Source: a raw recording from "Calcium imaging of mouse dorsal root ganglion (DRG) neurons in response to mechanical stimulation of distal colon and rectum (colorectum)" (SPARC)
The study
The authors keep mouse dorsal root ganglia (DRG) connected to the distal colon and rectum (colorectum) ex vivo, and image neurons while stimulating the colorectum by distension, mucosal shear and chemicals, to characterise the afferents and map where they lie across ganglia.

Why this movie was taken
It is one of many recordings collected to find responding neurons. It shows the L1 DRG of mouse 20200907 (saline group; sex not given). VGLUT2 sensory neurons express the calcium sensor GCaMP6f (brighter when calcium rises); widefield. The stimulus, read from the file name, is graded colorectal distension (15 to 60 mmHg); onset times are not recorded. Only a small share of neurons serve the colon, and the recording was not chosen for what it shows. Left: fluorescence, reduced in size. Right: same field, aligned, each spot's rise over its baseline relative to its surroundings (black none, white 8%), lightly smoothed; it hides whole-field changes, and focus shifts, movement, debris or dust can light it up. 175 frames, one in 7 of 1225, so brief events can be missed. No time stamps (complete recordings in this series last about 30 to 35 s); scale unknown.

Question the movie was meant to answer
Do any neurons in this ganglion change calcium during colorectal distension, and if so which, when and for how long?

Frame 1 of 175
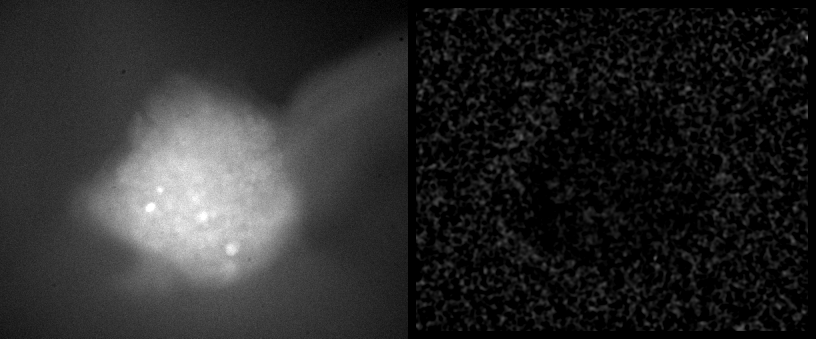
This ganglion is a dense cluster of sensory cell bodies, with a pale trunk leaving one flank that is probably its spinal nerve or root. Each neuron is pseudounipolar: one axon branch runs to a peripheral target and the other to the spinal cord. From other work, L1 colonic afferents reach the gut mainly through the lumbar splanchnic nerve. Stretch of the gut wall opens mechanosensitive channels in their endings, and spikes that invade the soma open voltage-gated calcium channels. GCaMP6f reports that calcium entry, so a soma should brighten within a fraction of a second of firing and fade more slowly as calcium is cleared. Graded distension from 15 to 60 mmHg tests which neurons are recruited, with low- and high-threshold afferents expected to join at different pressures.

For now the ganglion looks quiet. The rise map shows only fine grain, with no soma-sized spot above baseline. The diffuse glow is resting GCaMP6f summed through the ganglion's depth, which blurs most individual neurons. A few somata, on the side away from the trunk, are already bright but show no clear rise, so they probably hold more sensor or have high resting calcium, perhaps from injury. Their brightness alone does not mark them as colonic afferents.

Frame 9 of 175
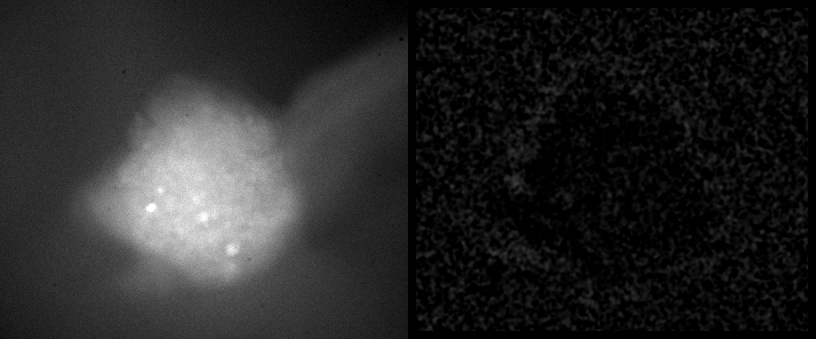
No neuron has clearly responded yet. Over this interval, about 1.5 s if the recording lasts the usual 30 to 35 s, the interior of the ganglion, where most somata are packed, stays dark on the rise map. The few bright somata hold their places without a rise of their own, which fits a steady store of sensor or steady resting calcium rather than ongoing bursts of firing.

The one persistent signal is a faint, patchy band along the ganglion's margin opposite the trunk, strongest near its tapered end. It appears within the first few frames and then neither sharpens into a soma nor climbs and decays as a GCaMP6f transient should. It is more likely a slight shift or focus change at the tissue edge than afferent firing, although a weak, out-of-focus neuron there cannot be excluded.

Without onset times, this quiet could mean the colorectum is not yet distended, or that no afferent visible here has reached threshold.

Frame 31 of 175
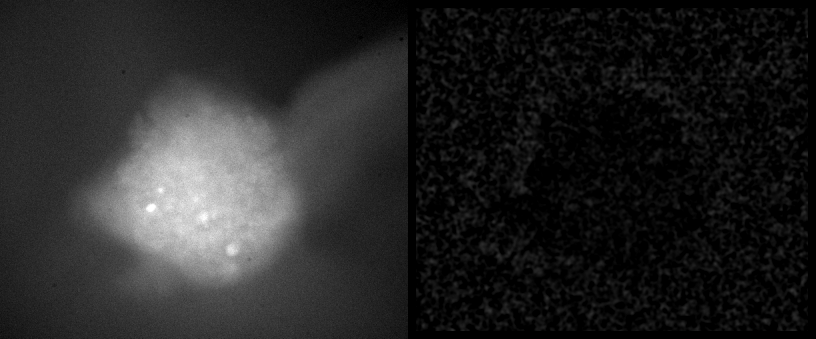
Two neurons make the first, weak calcium responses, while the rest of the ganglion stays silent for roughly another 4 s. Near the margin, just beyond the brightest soma, a compact soma-sized spot appears at frame 24, reaches a rise of a little over 2% at 25 and fades by about 29, close to 1 s on the usual recording length. A jump followed by a slower fade fits one or a few spikes: in this group's earlier work on lumbosacral ganglia, a single spike usually raised GCaMP6f by at least 3% and the soma cleared within 1 to 2 s (PMC6513768). The same soma brightens slightly in the fluorescence itself, so noise or drifting debris is unlikely.

Deeper in the ganglion, a softer patch rises by only about 1% between frames 23 and 34, strongest near 28. It is probably a neuron below focus, firing weakly. Its overlap with the marginal cell could mean a shared drive, such as a first pressure step, or chance.

The marginal band lingers but is fainter and still does not resolve into a cell, which further favours an edge effect over firing. The bright somata stay steady, consistent with resting sensor signal.

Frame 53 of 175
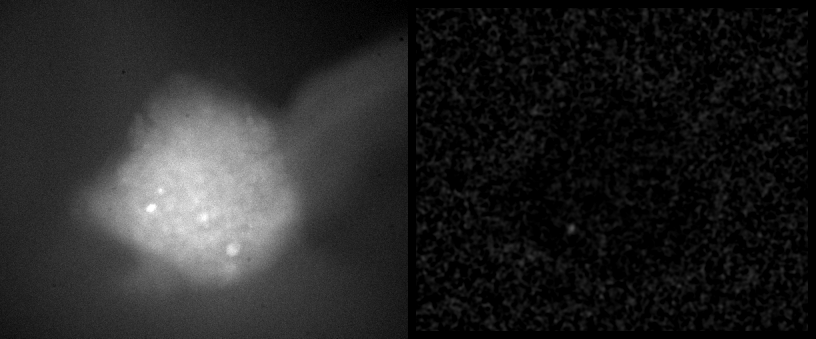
A neuron next to the one that blipped around frame 25 now fires intermittently. A compact, soma-sized spot appears inside the ganglion, between the brightest soma and the nearby margin, from about frame 39, peaks near 41, falls back at 43 to 44, hovers near 1% and returns at the same place as strongly, close to 2%, at frame 53. That is about 2.5 s on the usual recording length. A return to one fixed site fits a cell better than drifting debris. Spikes in short bursts would each let calcium in, and clearance between them would let GCaMP6f dim. The spot lies more than one soma width inward of the earlier site, which stays dark throughout, so this is a second cell and not a repeat by the first.

The rise is only about 2%, perhaps because glow from surrounding cells dilutes it. Distension-evoked and spontaneous firing both remain possible. The bright somata stay steady, so there is no broad recruitment.

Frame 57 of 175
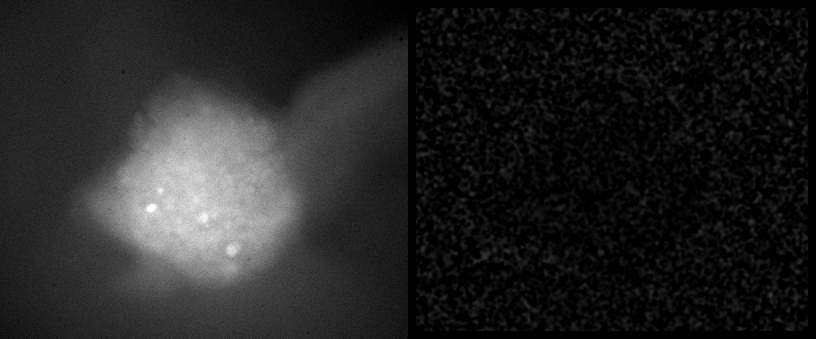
The candidate neuron seems to have stopped firing and cleared its calcium. Its soma-sized spot beside the brightest soma is still clear at frame 54, weak at 55 and lost in the grain by 56 and 57, a fall over roughly half a second on the usual recording length. That stepwise fade at one fixed site is what GCaMP6f should show after a short burst, as pumps and intracellular stores remove calcium and the sensor releases it. The much brighter soma next to it shows no matching flicker, which argues against a tissue shift, since movement should disturb that high-contrast cell first.

So the cell, if it is one, probably fires in brief bursts rather than continuously. A slowly adapting afferent held under steady stretch would be expected to keep its signal up, so this pattern fits sporadic or spontaneous firing, or drive close to threshold, at least as well. No other neuron joins in.

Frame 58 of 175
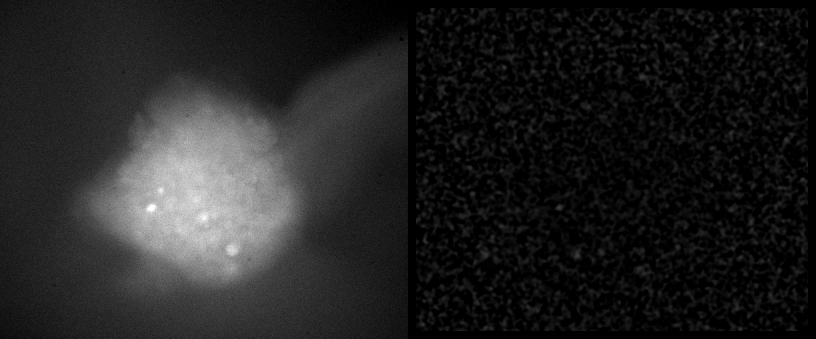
One neuron at the ganglion's edge may be starting a brief burst in this step of about 0.2 s on the usual recording length. A faint, soma-sized rise of about 1% emerges near the margin, farther out than the two cells seen so far. A few spikes could start a GCaMP6f rise this small, but one sample cannot establish it; a real burst should take several samples to clear.

The faint point at the brightest soma has a different origin. The whole field, including the background outside the tissue, has begun to lose light by a nearly equal amount, probably stray light, and a soma that stands far above its surroundings then seems to rise relative to them. Its appearance is not evidence of firing. With nothing sustained in other somata, there is still no sign of broad recruitment by distension.

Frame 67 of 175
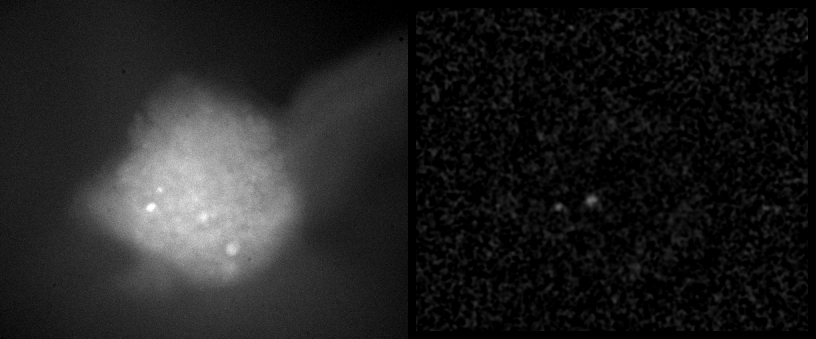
The deeper neuron, on the far side of the brightest soma from the margin, now makes the most convincing calcium response so far. Its site, which brightened only weakly near frame 28, is barely above the grain at frame 61, forms a compact, soma-sized rise by 63, peaks at about 3% at 65 and is only slightly dimmer at 67. A climb over about half a second, then a slower start to the decline, fits a burst of spikes loading the soma with calcium faster than it is cleared. The cell has no conspicuous resting glow, so a small tissue shift is an unlikely cause. It could be a colonic afferent reaching its stretch threshold, but without pressure timing, spontaneous firing remains possible.

The edge neuron's rise peaks near 2% at 59 and is mostly gone by 61, so it was probably a brief burst. The brightest soma's weak rise dips around 63 to 65 and strengthens at 67, but it follows the whole-field light, which partly recovers and then falls again, so it does not report firing. Recruitment remains sparse.

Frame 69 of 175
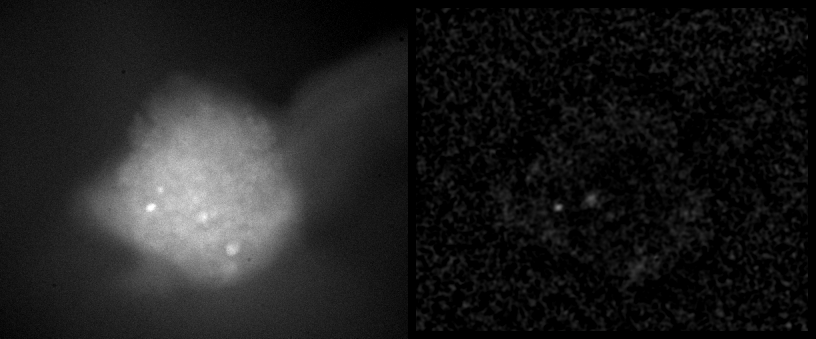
The deeper neuron is probably clearing calcium after its burst. Its rise is slightly weaker at frame 68 and clearly fainter at 69, still at the same site, over about 0.4 s on the usual recording length. Having climbed by 63 and stayed up through 67, it now fades gradually, as expected when spiking slows or stops and pumps and stores outpace calcium entry. If the colorectum is being held stretched, this would suggest an adapting response, but spontaneous firing would look the same.

The brightest soma goes the other way and faint, broad patches emerge around the ganglion's margin, without resolving into somata. Both accompany a further loss of light across the whole field, background included, while the tissue does not move measurably. Stray light falling away explains them better than firing or a tug from the gut, and I would not read them as recruitment.

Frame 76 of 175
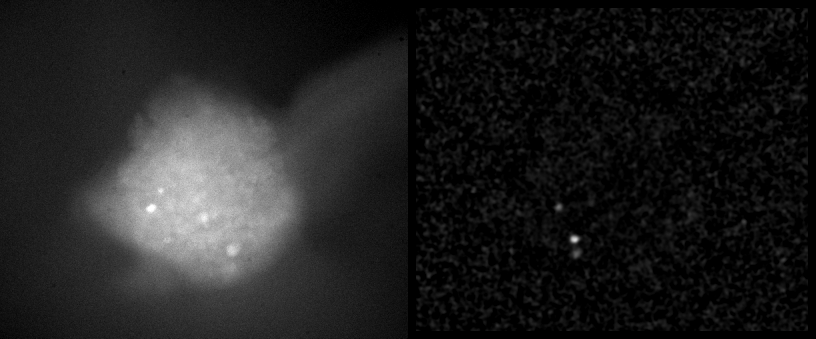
Two neighbouring neurons near the ganglion's margin now load with calcium one after the other, the clearest activity so far. The first is the edge cell that flickered at frame 59: it appears at frame 70, peaks at about 4.5% at 71 and then fades through 76. The second, just inside it, is at the site of the blip near frame 25, so this is its second burst and a stronger one: it emerges at 74 and is still climbing past 4% at 76, about 0.4 s later on the usual recording length. A fast rise and slower decline in the first cell fit a spike burst followed by clearance. Their staggered timing argues against one movement lighting both.

Rising gut pressure could be crossing successive thresholds, but spontaneous firing, or coupling between neighbours through satellite glia as reported in other DRG work (PMC9916822), could also produce this sequence.

The deeper neuron is almost back in the grain by 76, completing a transient of roughly 2.5 to 3 s. The brightest soma's modest rise eases as stray light begins to return, which again speaks against firing there.

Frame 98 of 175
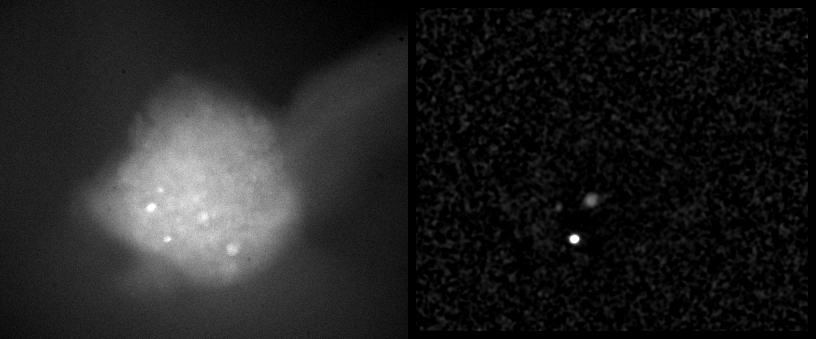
The inner neuron of the marginal pair is in sustained activity, the strongest and longest response so far. Its calcium climbs in stages: it jumps within about a second to roughly half its eventual height by frame 77, levels off until about 84, then climbs again to 98, about 4 s in all on the usual recording length. By then it is at the top of the rise map and its once-faint soma stands out in the fluorescence itself. A first burst, then a second increase in spike rate, would bring calcium in faster than pumps and stores remove it, as a slowly adapting afferent might do under rising stretch, though pressure timing is still missing.

Its edge neighbour behaves differently: its rise is nearly gone by 80, returns to about 2% at 94 and is lost again by 98. Such brief firing beside a steady climb argues against shared movement and against tight coupling between the two.

The deeper soma, the one that fired around 61 to 76, emerges faintly from about 88 to 91 and strengthens through 98. Its repeat supports a real neuron; its broad, soft outline suggests it lies below focus. Recruitment remains sparse.

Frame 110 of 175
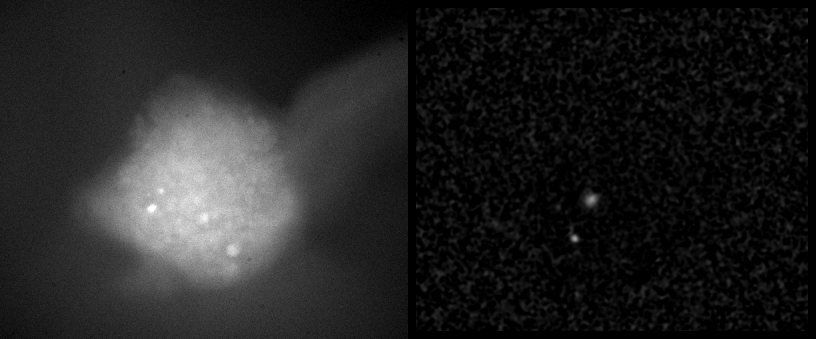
The inner neuron of the marginal pair is now clearing its large calcium load, so its spiking has probably slowed or stopped. Its soma is already dimmer in the fluorescence by frame 102 and has almost merged with the background glow by 110. Its rise leaves the top of the map, pauses with a small rebound near 107, as a few more spikes would give, and falls to a modest remnant, about 2 s on the usual recording length. In this group's earlier recordings GCaMP6f in DRG somata usually returned to baseline within 1 to 2 s of firing (PMC6513768), so tapering spikes or slow mitochondrial release after heavy loading may prolong this decay. The whole response has lasted roughly 7 s. Falling pressure, adaptation or the end of a spontaneous burst could each explain it.

The deeper neuron does not follow: its rise persists and strengthens by 108 to 110, which argues against a shared focus change and suggests continued firing. A new site farther inside lights at 105, peaks at about 2.5% at 106 and is gone by 110, probably a brief burst in another neuron; the tissue shifts slightly at the same moment, but stays shifted while this spot fades. The weak patch just inward of the fading cell at 108 and 109 is at the site of the neuron that fired in bursts between frames 39 and 56, so it is probably that cell again.

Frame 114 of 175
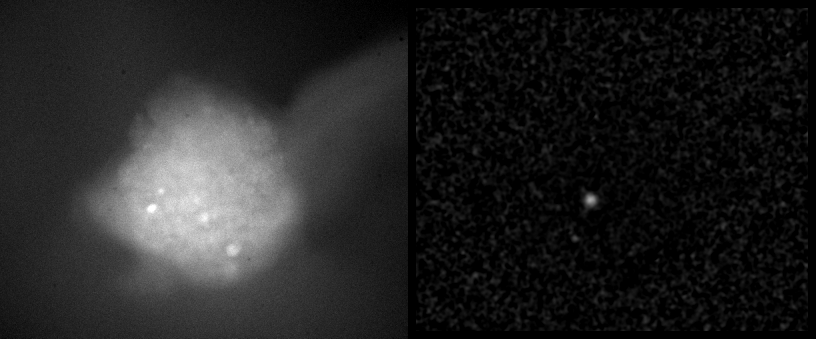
The two most active neurons have now separated: the inner neuron of the marginal pair has almost finished clearing its calcium, while the deeper neuron stays loaded. Over about 0.8 s on the usual recording length, the marginal cell's remnant shrinks until it is only just above the grain at frames 113 and 114. This tail, with no new upstroke, suggests little or no further spiking while pumps and stores remove what is left.

The deeper neuron dips slightly at 111, no more than flicker, and is as strong or slightly stronger by 113 to 114. It has been up for over 4 s, longer than its first transient, so its spikes are probably still bringing calcium in. If both cells are colonic afferents, they must differ in threshold or adaptation, but without pressure timing independent spontaneous activity fits too.

The weak rise in the inward neighbour of the marginal cell is back in the grain by 111, after roughly half a second, as a few spikes in that cell would leave. No other neuron joins in.

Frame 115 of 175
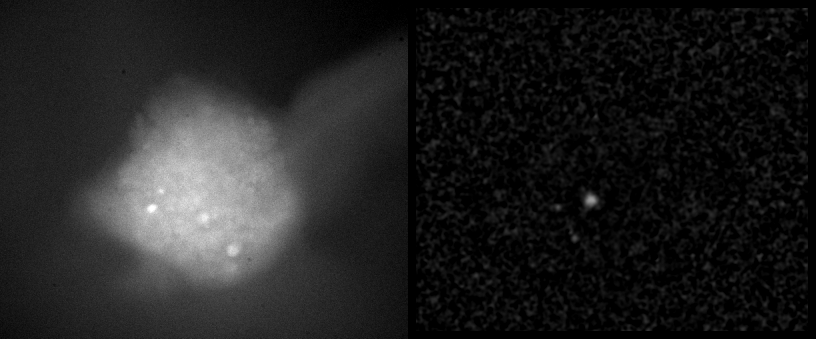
The deeper neuron still holds its calcium load. Its rise is about as strong at frame 115 as at 114, so spikes are probably still bringing calcium in about as fast as pumps and stores remove it. The inner marginal neuron's remnant does not shrink further in this step of about 0.2 s on the usual recording length. That is too short to tell a slow clearance tail from a few late spikes.

A faint rise returns at the brightest soma, but it is not a newcomer to the response: the whole field starts to lose light again in the same step, background included, and the soma again only seems to rise relative to its dimmer surroundings. No previously silent neuron joins in, so activity stays sparse, and its link to distension remains unproven without pressure timing.

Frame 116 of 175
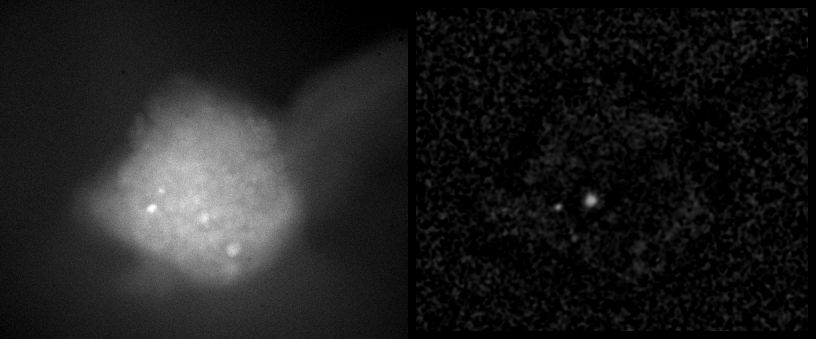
The deeper neuron is still holding its calcium load. Its rise is essentially unchanged from frame 115, so spikes are probably still matching clearance, although about 0.2 s on the usual recording length is too short to rule out the start of a slow decline. The inner marginal neuron's remnant is slightly fainter, which favours a clearance tail over the late spikes I left open at frame 115.

The brightest soma's rise becomes a compact spot and a faint mottling spreads across much of the ganglion, without resolving into cells. Both come with a steep further loss of light over the whole field, including outside the tissue, with no measurable movement, so neither reports calcium. The mottling is not recruitment: no previously silent neuron joins in.

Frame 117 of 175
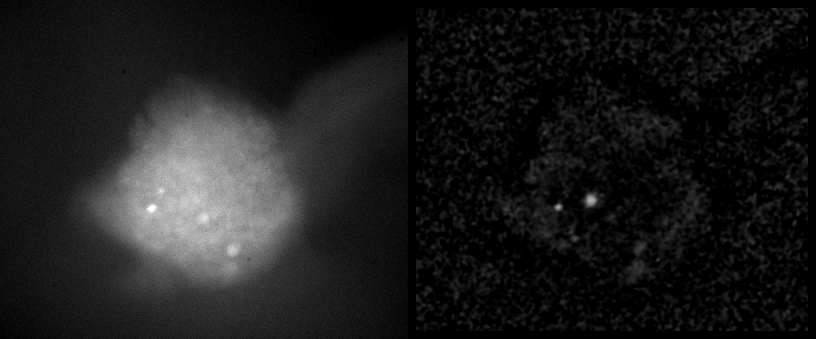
The deeper neuron still holds its calcium, with no loss since frame 116, so spikes probably continue to offset clearance. The inner marginal neuron keeps only a faint remnant that neither clearly rebounds nor fades further in this step of about 0.2 s on the usual recording length, consistent with a slow tail of pumping and store release.

The brightest soma's rise and the mottling over the ganglion both grow again, with broad patches near another steadily bright soma by the margin. They keep pace with the fall in light across the field, and the other bright somata stand no higher above their surroundings in the fluorescence than before. Loss of stray light explains the shared timing better than many neurons being recruited at once. The deeper neuron's load predates this disturbance, so its response still stands.

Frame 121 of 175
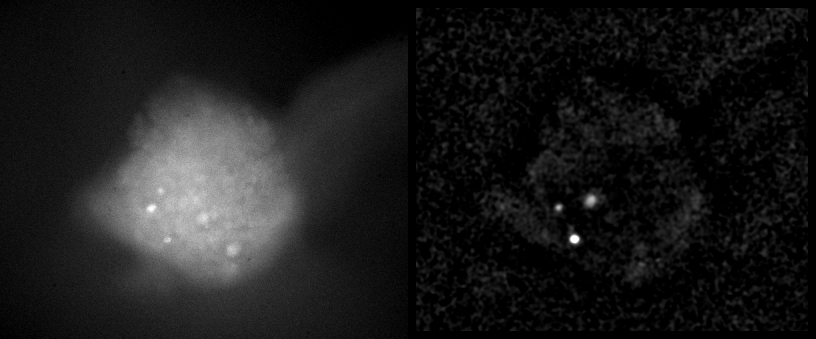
The inner neuron of the marginal pair fires again, so its earlier decay did not end its activity. From the faint remnant at frame 117, its rise strengthens at 118, is strong by 119 and reaches the top of the map at 120 to 121, while its soma stands out again in the fluorescence. It gains nearly its full height in one upstroke of about 0.8 s on the usual recording length, where the first response jumped to about half and then took some 4 s in all to reach its peak. That suggests a denser spike burst, perhaps added to calcium not yet cleared. A new pressure step could re-excite an afferent this way, but so could spontaneous bursting.

A faint rise also appears on its inward side from about 117, peaking near 120. It lies at the site of the inward neuron seen firing earlier and begins slightly before the marginal cell's upstroke, so weak firing in that neighbour is likelier than the marginal cell's own axon stem, though some scattered light cannot be excluded.

The deeper neuron stays loaded at its highest level so far, and the brightest soma keeps its false rise. The field light has almost stopped falling by 118, so the dimming cannot explain this upstroke.

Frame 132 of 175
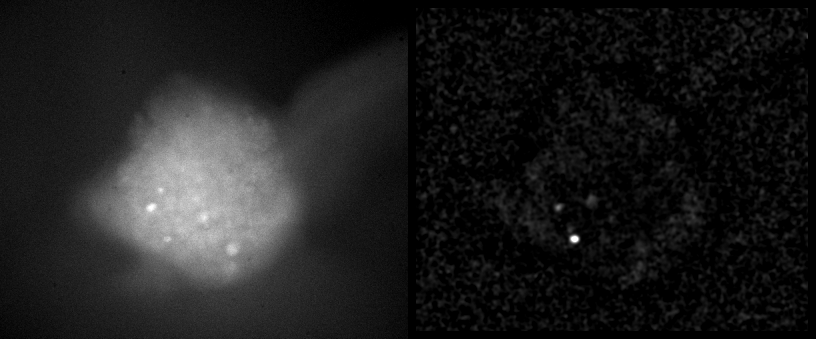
The two active neurons part again: the deeper neuron clears its calcium while the inner marginal neuron stays heavily loaded. The deeper cell's rise weakens from about frame 122 and is only about a third of its peak by 132, about 2 s on the usual recording length. So gradual a loss suggests its spiking tapered as pumps and stores caught up, ending a second response of roughly 8 s. Its decline is well under way before the field light starts to return at 131, so the light change cannot explain it.

The marginal neuron remains at the top of the rise map, probably because spikes keep replacing the calcium it clears. The map's ceiling hides part of the story: in the fluorescence its soma peaks near 123, then falls by roughly a third by 129 and recovers slightly, so firing has eased without stopping. Held stretch could sustain one afferent while another adapts, but independent spontaneous firing fits too.

The brightest soma's rise weakens by 132 and the mottling fades as the stray light returns. No new neuron is recruited.

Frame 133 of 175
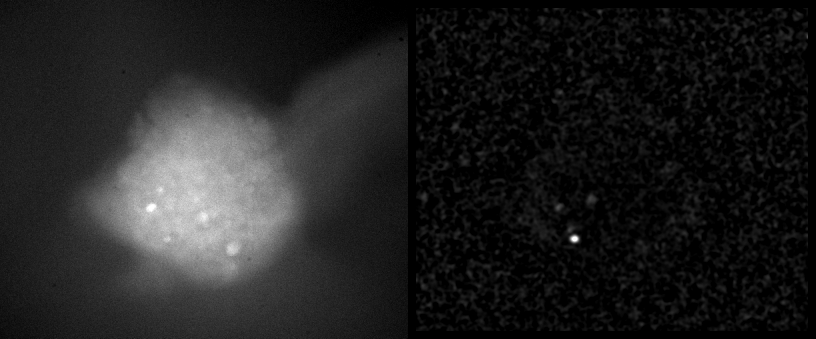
The inner marginal neuron still holds a heavy calcium load, while little else changes in this step of about 0.2 s on the usual recording length. Its rise stays at the top of the map, but its spot is slightly smaller and its soma looks a little dimmer in the fluorescence. Clearance may be starting to outpace calcium entry, although one sample cannot separate that from flicker.

The faint patch on its inward side is slightly clearer, at the site of the inward neuron that has already fired in brief bursts. It strengthens as the marginal cell weakens, so weak firing in that neighbour is more likely than scattered light.

The deeper neuron keeps its faint remnant without a new upstroke, as a slow clearance tail would. The brightest soma's rise weakens again with the mottling as light returns across the field. No new neuron is recruited.

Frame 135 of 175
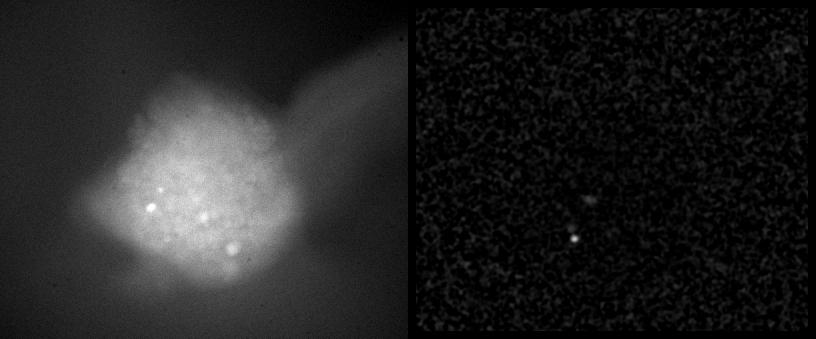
The inner marginal neuron is now clearing its calcium, confirming the turn I could only suspect at frame 133. Its rise comes off the top of the map at 134 and is clearly weaker by 135, about 0.4 s on the usual recording length, while its soma sinks almost into the background glow. Spiking has probably slowed sharply or stopped, leaving pumps and stores to dominate, after roughly 3 s of heavy loading in this second response. Falling pressure, adaptation or the end of a spontaneous burst all still fit.

The inward neighbour's faint rise holds steady as the marginal neuron dims. Scattered light should fade with its source, so this is better read as weak firing in a separate cell.

The deeper neuron keeps its faint remnant, so a general focus loss is unlikely to explain the marginal cell's fall. The brightest soma's rise almost disappears along with the mottling as the field regains its light, as expected if neither reported calcium.

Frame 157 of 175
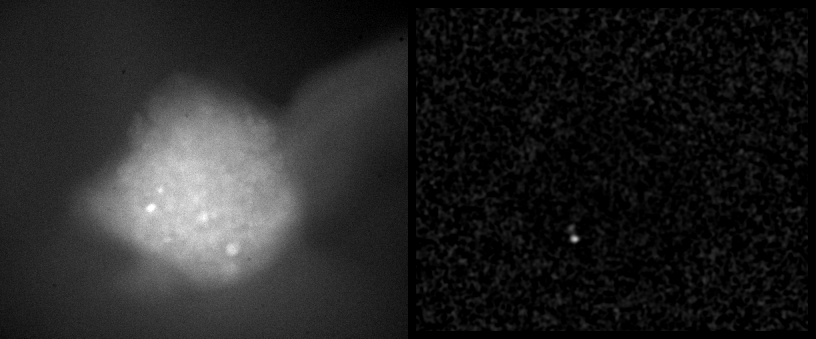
The inward neighbour of the inner marginal neuron now makes its strongest response, and the two cells overlap for the first time at high level. Its calcium jumps between frames 135 and 138 while the marginal cell is still dimming, peaks above 4% at 140 and is almost gone by 145, a transient of roughly 1.5 to 2 s on the usual recording length. Scattered light or the marginal cell's axon stem should not rise as that soma falls, so a separate neuron is firing.

The marginal neuron then interrupts its own clearance with a short burst: its rise falls to about 2% at 138, rebounds to nearly 4% at 141 and falls again by 144. From 145 it loads a further time, reaches the top of the map by 150 with its soma showing again in the fluorescence, holds to 153, dips by 155 and partly recovers at 157. Its neighbour returns in smaller peaks near 150 and 155, the second as the marginal cell dips, so it is firing on its own. Pressure steps, shared drive or intrinsic bursting could all produce this. Gut contraction is less likely if the bath held nifedipine, as in this group's earlier preparation (PMC6513768).

The deeper neuron's remnant sinks into the grain and does not return, so recruitment stays sparse.

